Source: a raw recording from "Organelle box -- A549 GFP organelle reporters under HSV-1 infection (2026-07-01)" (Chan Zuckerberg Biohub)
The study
Live A549 human lung adenocarcinoma cells, each well carrying one GFP-tagged organelle marker, are filmed uninfected or with mCherry-tagged herpes simplex virus 1 at MOI 3, on a spinning-disk confocal.

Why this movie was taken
It is one of 16 infected fields for the G3BP1 marker; nine uninfected fields from well A5 serve as controls. The collection pairs organelle reporters with label-free, nuclear and virus images; nobody chose this field for what it shows. Four panels show the same field. Top left: GFP-tagged G3BP1, a marker for stress granules, as a maximum projection that may not span the cells' whole depth. Top right: label-free phase reconstructed from brightfield, one plane. Bottom left: the virus's mCherry, which fills infected cells, one plane. Bottom right: Hoechst (DNA), one plane. There are 7 frames, at 0, 3, 6, 9, 12, 15 and 18 h after virus was added; 0.351 µm per pixel. Cells can move, divide or detach unseen between frames. Contrast is fixed, gamma 0.7, and the brightest parts can saturate. Bleaching, drift and focus are uncorrected. Fields of one well may overlap and are not independent replicates.

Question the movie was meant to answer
Do G3BP1 distribution, cell shape, nuclei and viral mCherry change over 18 h after virus is added, and if so, when and in which cells?

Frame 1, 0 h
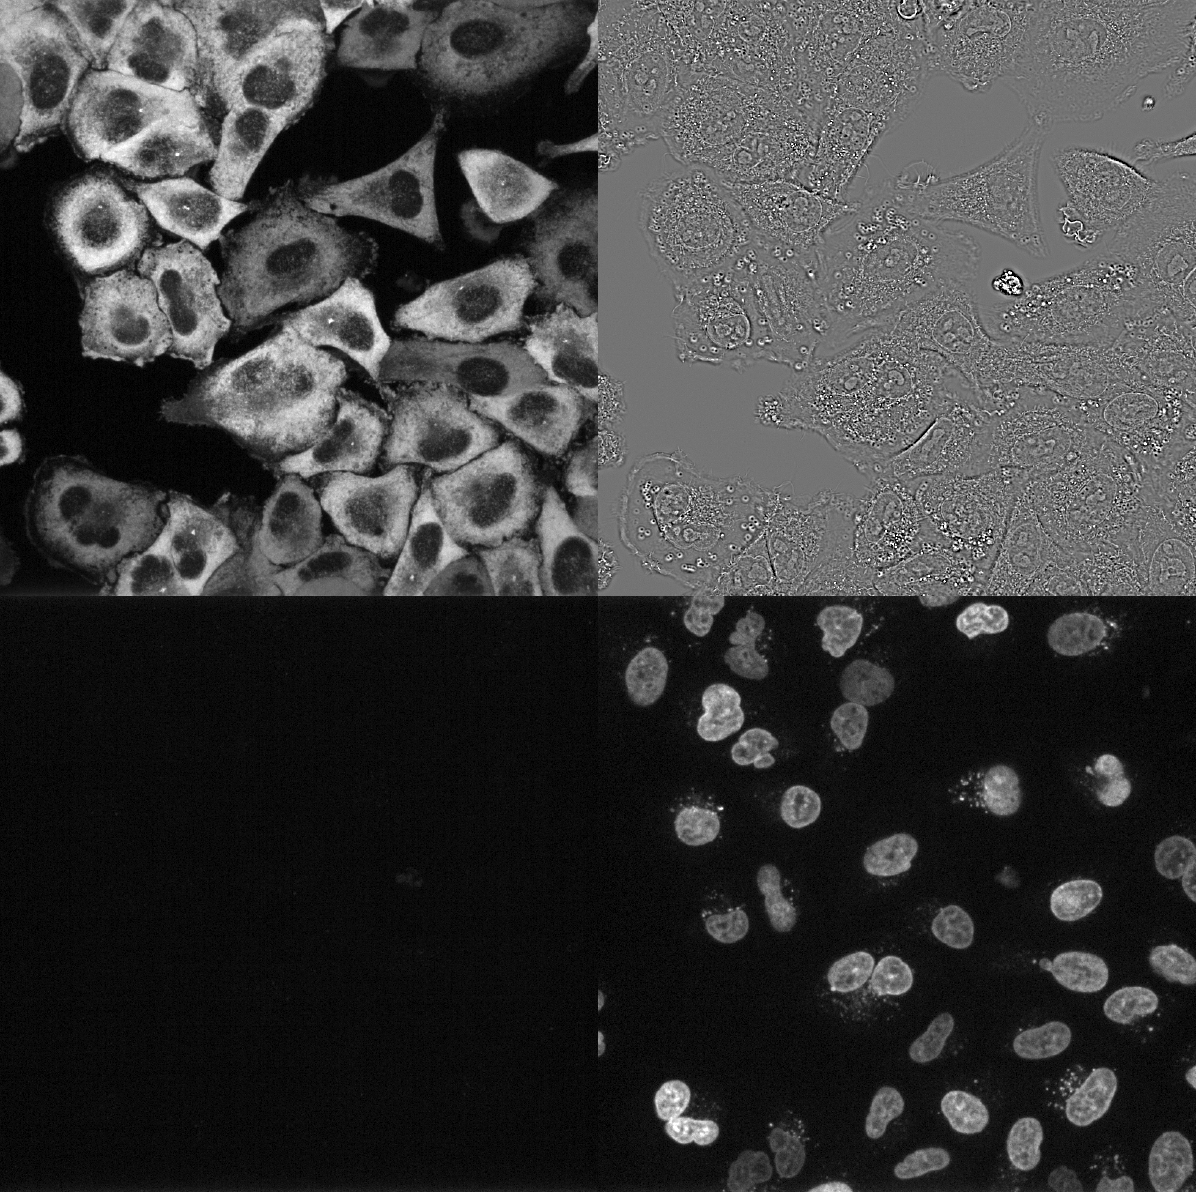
These A549 lung carcinoma cells are at rest with respect to both stress and infection: G3BP1 is spread through the cytoplasm and largely kept out of the nuclei, and no cell yet shows viral mCherry. G3BP1 is an RNA-binding protein. In other work, when translation initiation stalls, for instance after PKR senses double-stranded RNA and eIF2α is phosphorylated, G3BP1 binds the released mRNA and condenses with it into stress granules. HSV-1 makes such RNA but also encodes proteins that oppose this response, including ICP34.5, Us11 and the RNase vhs, so granules may form, stay suppressed or appear only briefly. The virus also replicates in the nucleus, where it can displace host chromatin.

A few cells carry one or two bright G3BP1 dots beside the nucleus, too few for a typical stress response; they may be small pre-existing assemblies. Brightness differs between neighbours, probably reflecting reporter level and cell thickness. The cells are spread and attached in a patchy sheet with open gaps, and their nuclei are mostly smooth ovals, some lobed or paired, with textured chromatin. Faint Hoechst specks beside some nuclei are probably dye held in vesicles. Virus may already be binding or entering, but nothing here shows it.

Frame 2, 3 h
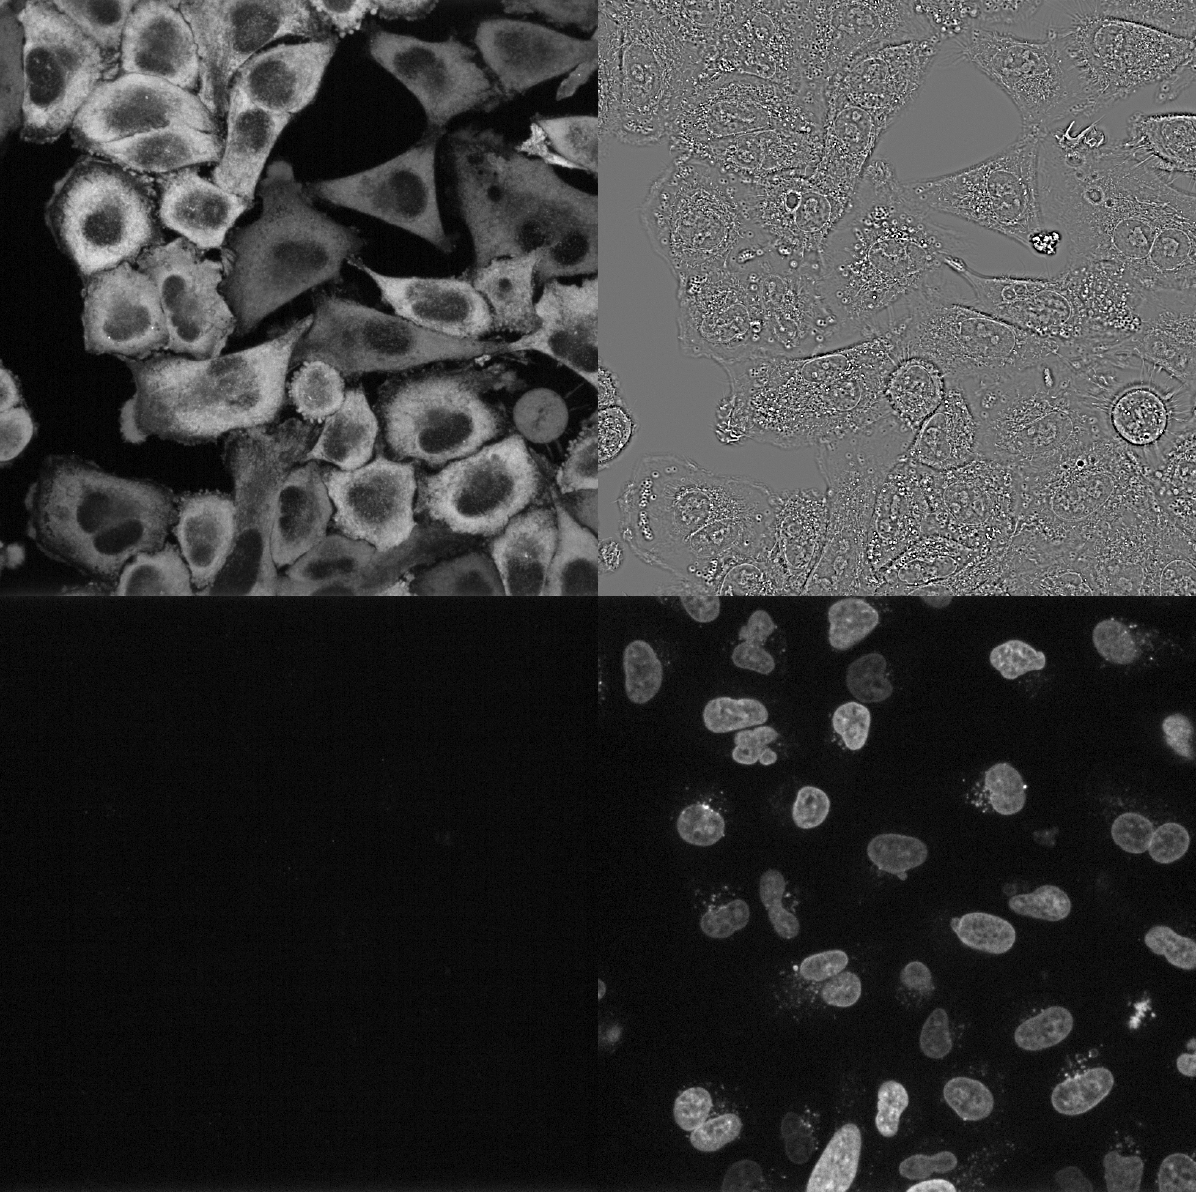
Infection has no visible effect on the cells yet: G3BP1 stays spread through the cytoplasm, nuclei keep their textured chromatin, and no cell shows viral mCherry. In other work, HSV-1 genomes reach the nucleus and immediate-early genes switch on within these first hours, so entry may be well under way; fluorescent protein must still accumulate and mature.

Stress granules have not formed. The bright perinuclear G3BP1 dots are in fact fewer and fainter than at 0 h, so those assemblies were probably transient, although a focus change could hide some.

The cell cycle continues in at least one cell near the right edge. It has rounded up on retraction fibres, and its chromosomes are condensed into an irregular mass. Its G3BP1 now fills the former nuclear area around a thin chromosome shadow, because the nuclear envelope has broken down. A smaller rounded cell nearer the centre keeps a compact nucleus; it may be a recent daughter or simply contracted. Neighbours shift and reshape around the gaps, as motile A549 cells do.

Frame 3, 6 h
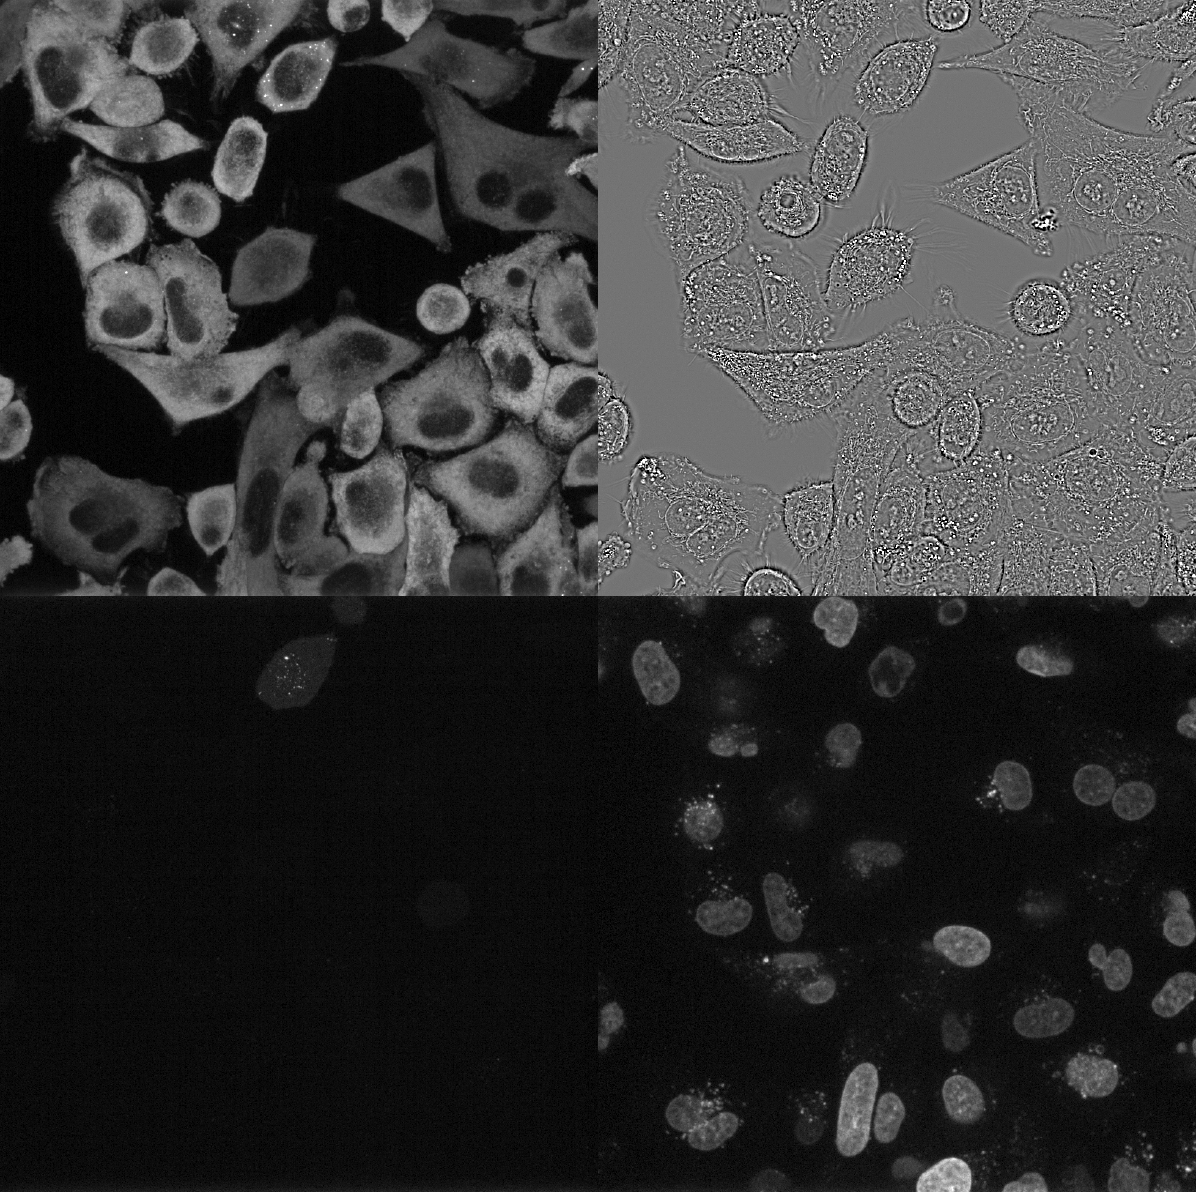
Infection is now visible, and the response is uneven. One contracted cell near the top edge has accumulated viral mCherry. Its chromatin has moved to the nuclear rim, leaving a darker interior, which fits viral replication compartments displacing host DNA. The same cell carries scattered cytoplasmic G3BP1 dots, while most neighbours keep diffuse G3BP1; its fine mCherry specks lie over the nucleus and coincide with none of these dots, so the dots are not signal overlap and are probably stress granules. Its broad neighbour at the top edge has bright dots too, mostly over the nucleus, yet shows no clear mCherry and keeps textured chromatin. Condensation can thus appear before the reporter does.

A rounded cell at the top edge has faint mCherry and similarly rim-bound chromatin. Another rounded cell right of centre is also faintly positive, though thickness could add to its signal.

The wider change is loss of spreading. Many cells without mCherry pull in, including the broad central cell, which left retraction fibres, and cell cover falls from about 79% to 70% of the field, whereas uninfected fields gain cover over the same hours. Infection is therefore probably loosening adhesion before its reporter is detectable. Hoechst also drops by about half in several nuclei, through chromatin change, dye loss or focus. The earlier mitotic cell is no longer rounded in place; its fate is uncertain.

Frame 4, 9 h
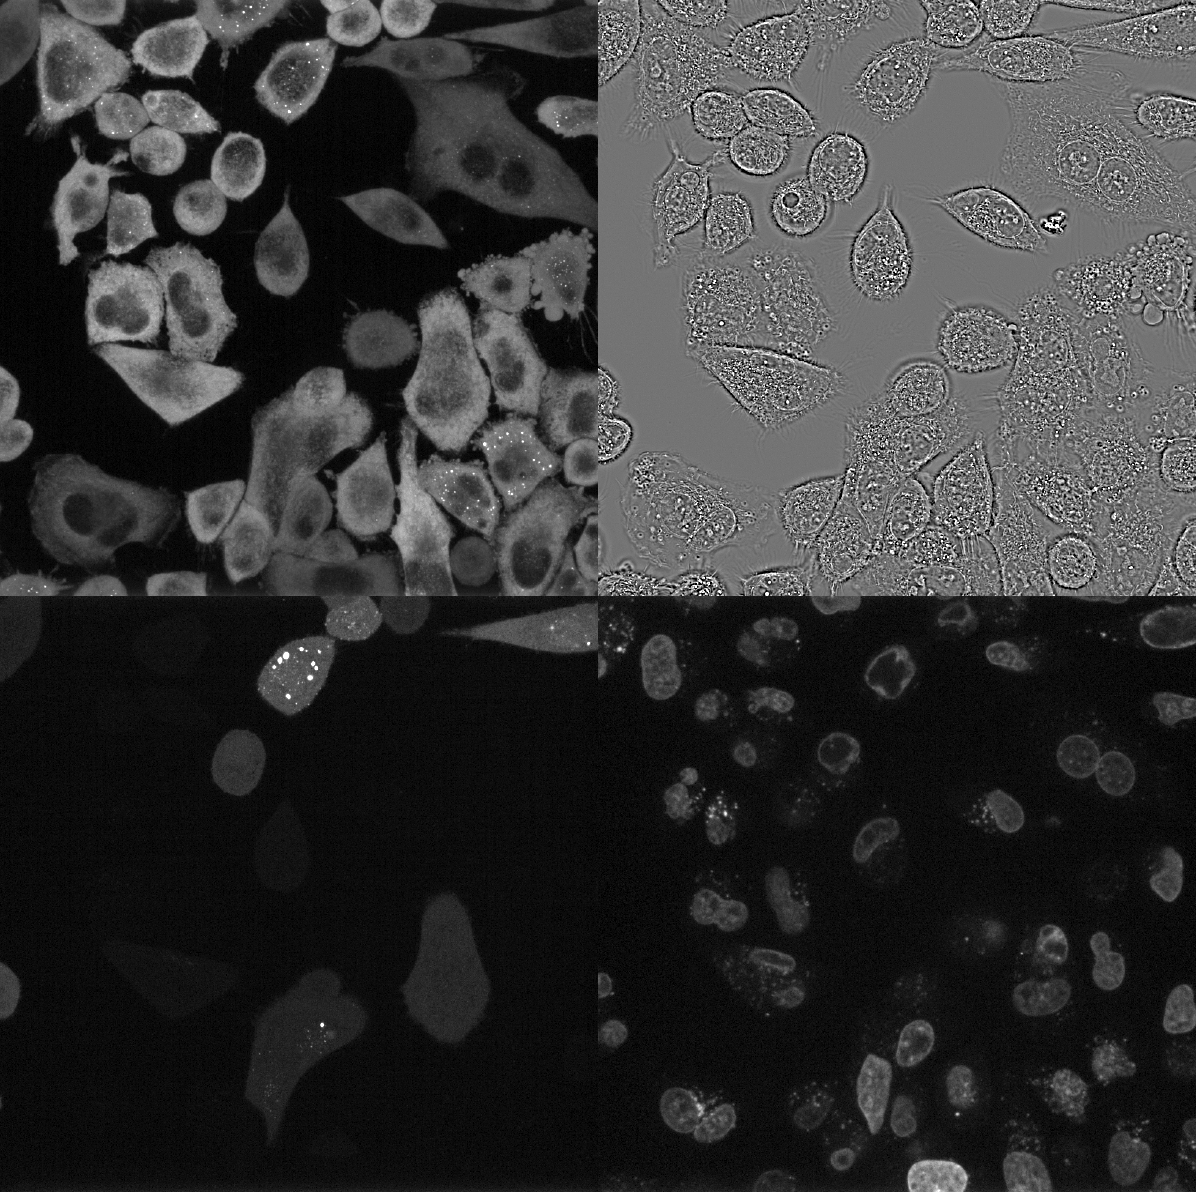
Infection now reads out in many more cells, and stress granules have formed mostly in different cells. About fifteen cells carry viral mCherry, several faintly. Most keep diffuse G3BP1, whereas two lower-right neighbours without detectable mCherry have condensed it into many bright cytoplasmic granules. They occupy the place of a single large cell seen at 6 h and each has an irregular nucleus, so they are probably its daughters, which would let division or a shared history explain their matching response. The broad top-edge cell, still without clear mCherry, now has cytoplasmic dots, and a blebbing cell at the right edge has small ones. One guess is that granule-bearing cells have stalled translation, which would also limit mCherry, while productive infection suppresses condensation; bystander stress is another.

The first positive cell remains an exception: its small cytoplasmic G3BP1 dots persist as its mCherry specks give way to bright globules around the nuclear rim, and the two signals stay largely separate.

The positive oval cell's nucleus has become a rim around a dark interior, consistent with expanding replication compartments. The rounded positive cell right of centre seems to have joined its neighbour: one mCherry-filled outline spans two nuclei, one hollowed. Fusion is possible, but so is overlap. Many cells have contracted, widening the gaps.

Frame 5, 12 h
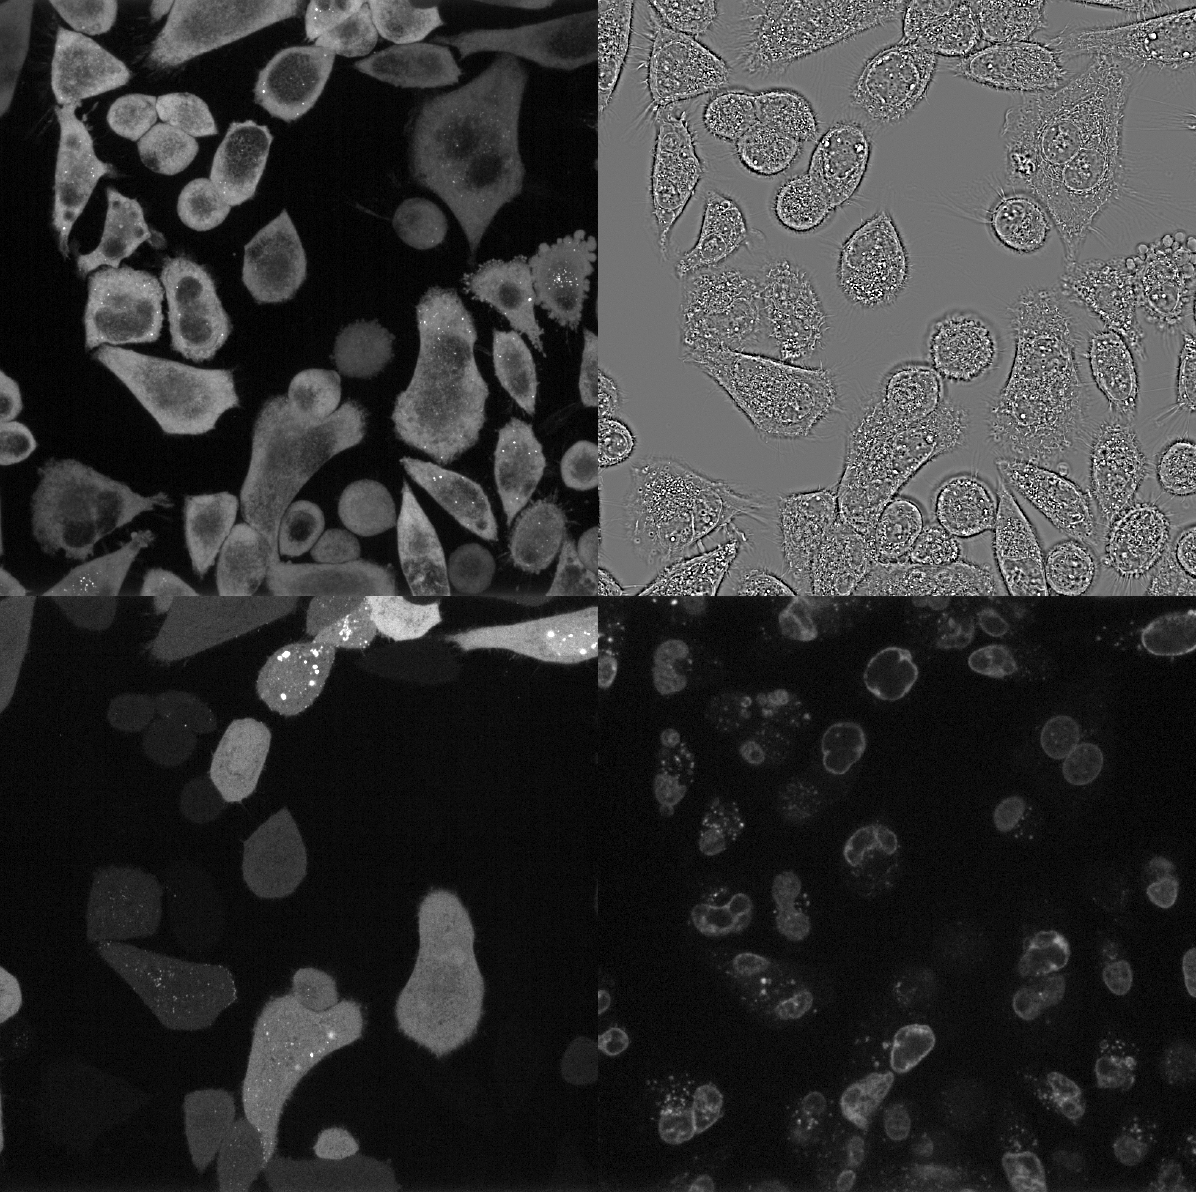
Infection has moved into a high-expression phase: roughly twice as many cells now carry viral mCherry, and most of those already positive have brightened. The oval cell and a small cell near the bottom edge rise steeply, whereas the three-cell cluster is only faintly positive, so cells are at different stages, probably through unequal virus dose or later spread. Chromatin now lines the nuclear rim in more positive cells, including the teardrop cell, fitting expanding replication compartments.

The two lower-right granule-bearing neighbours have narrowed. Granules become fewer in one of them and change little in number in the other. Their mCherry is barely above background, but their chromatin is already drawing to the nuclear rim around dark interiors, so both are probably infected despite the weak reporter and their granules need not be bystander stress. Small G3BP1 dots appear in the large positive cell right of centre, and those of the blebbing right-edge cell gather into a brighter cluster; most positive cells remain diffuse.

That large cell still encloses two nuclei in continuous mCherry, both now rim-bound, which favours shared cytoplasm over overlap. Several cells without mCherry have also rounded. In uninfected fields at this time the sheet stays spread and only occasional cells, some of them mitotic, are round, so this contraction probably belongs to infection and can precede the reporter.

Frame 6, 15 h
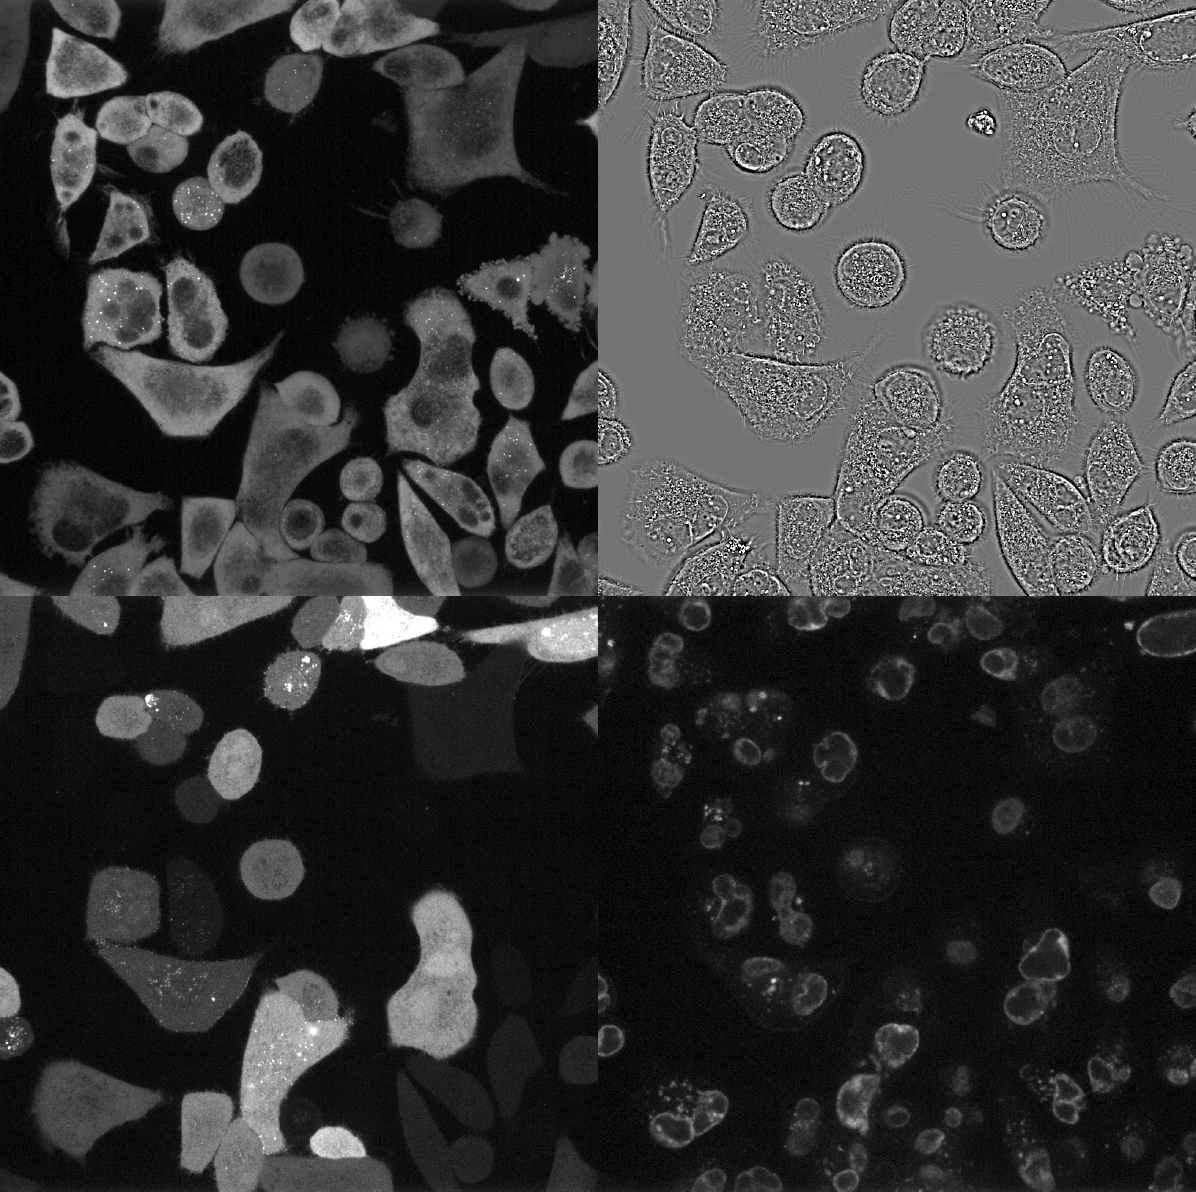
Infection is reaching the late-expressing cells, so most of the field now makes viral mCherry. The lens-shaped cell at the top and the broad lower-left cell rise sharply, and the large upper-right cell turns faintly positive. So does the lower-right group, apparently including the two neighbours that formed granules at 9 h, whose nuclei are now clearly hollow. Granule-free cells beside them turn positive in the same interval and are only slightly brighter, so the granules do not clearly mark a slower infection. Within the three-cell cluster, one member has pulled well ahead of the others.

G3BP1 is condensing again, selectively: dots multiply in the square paired-nucleus cell, in one of the lower-right granule-bearing neighbours, and in the faintly positive round cell beside the oval one, which had almost none at 12 h. The first positive cell, now shrunken and dimmer for G3BP1, has lost most dots while keeping mCherry globules. Some of the few remaining dots now coincide with globules, so at this stage signal overlap or shared structures cannot be excluded.

The teardrop cell has rounded and its Hoechst rim has become a diffuse patch; nuclear disruption or loss of focus could explain this. One round mCherry-negative cell near the bottom is replaced by two smaller ones, probably a division. The blebbing right-edge cells remain without clear mCherry.

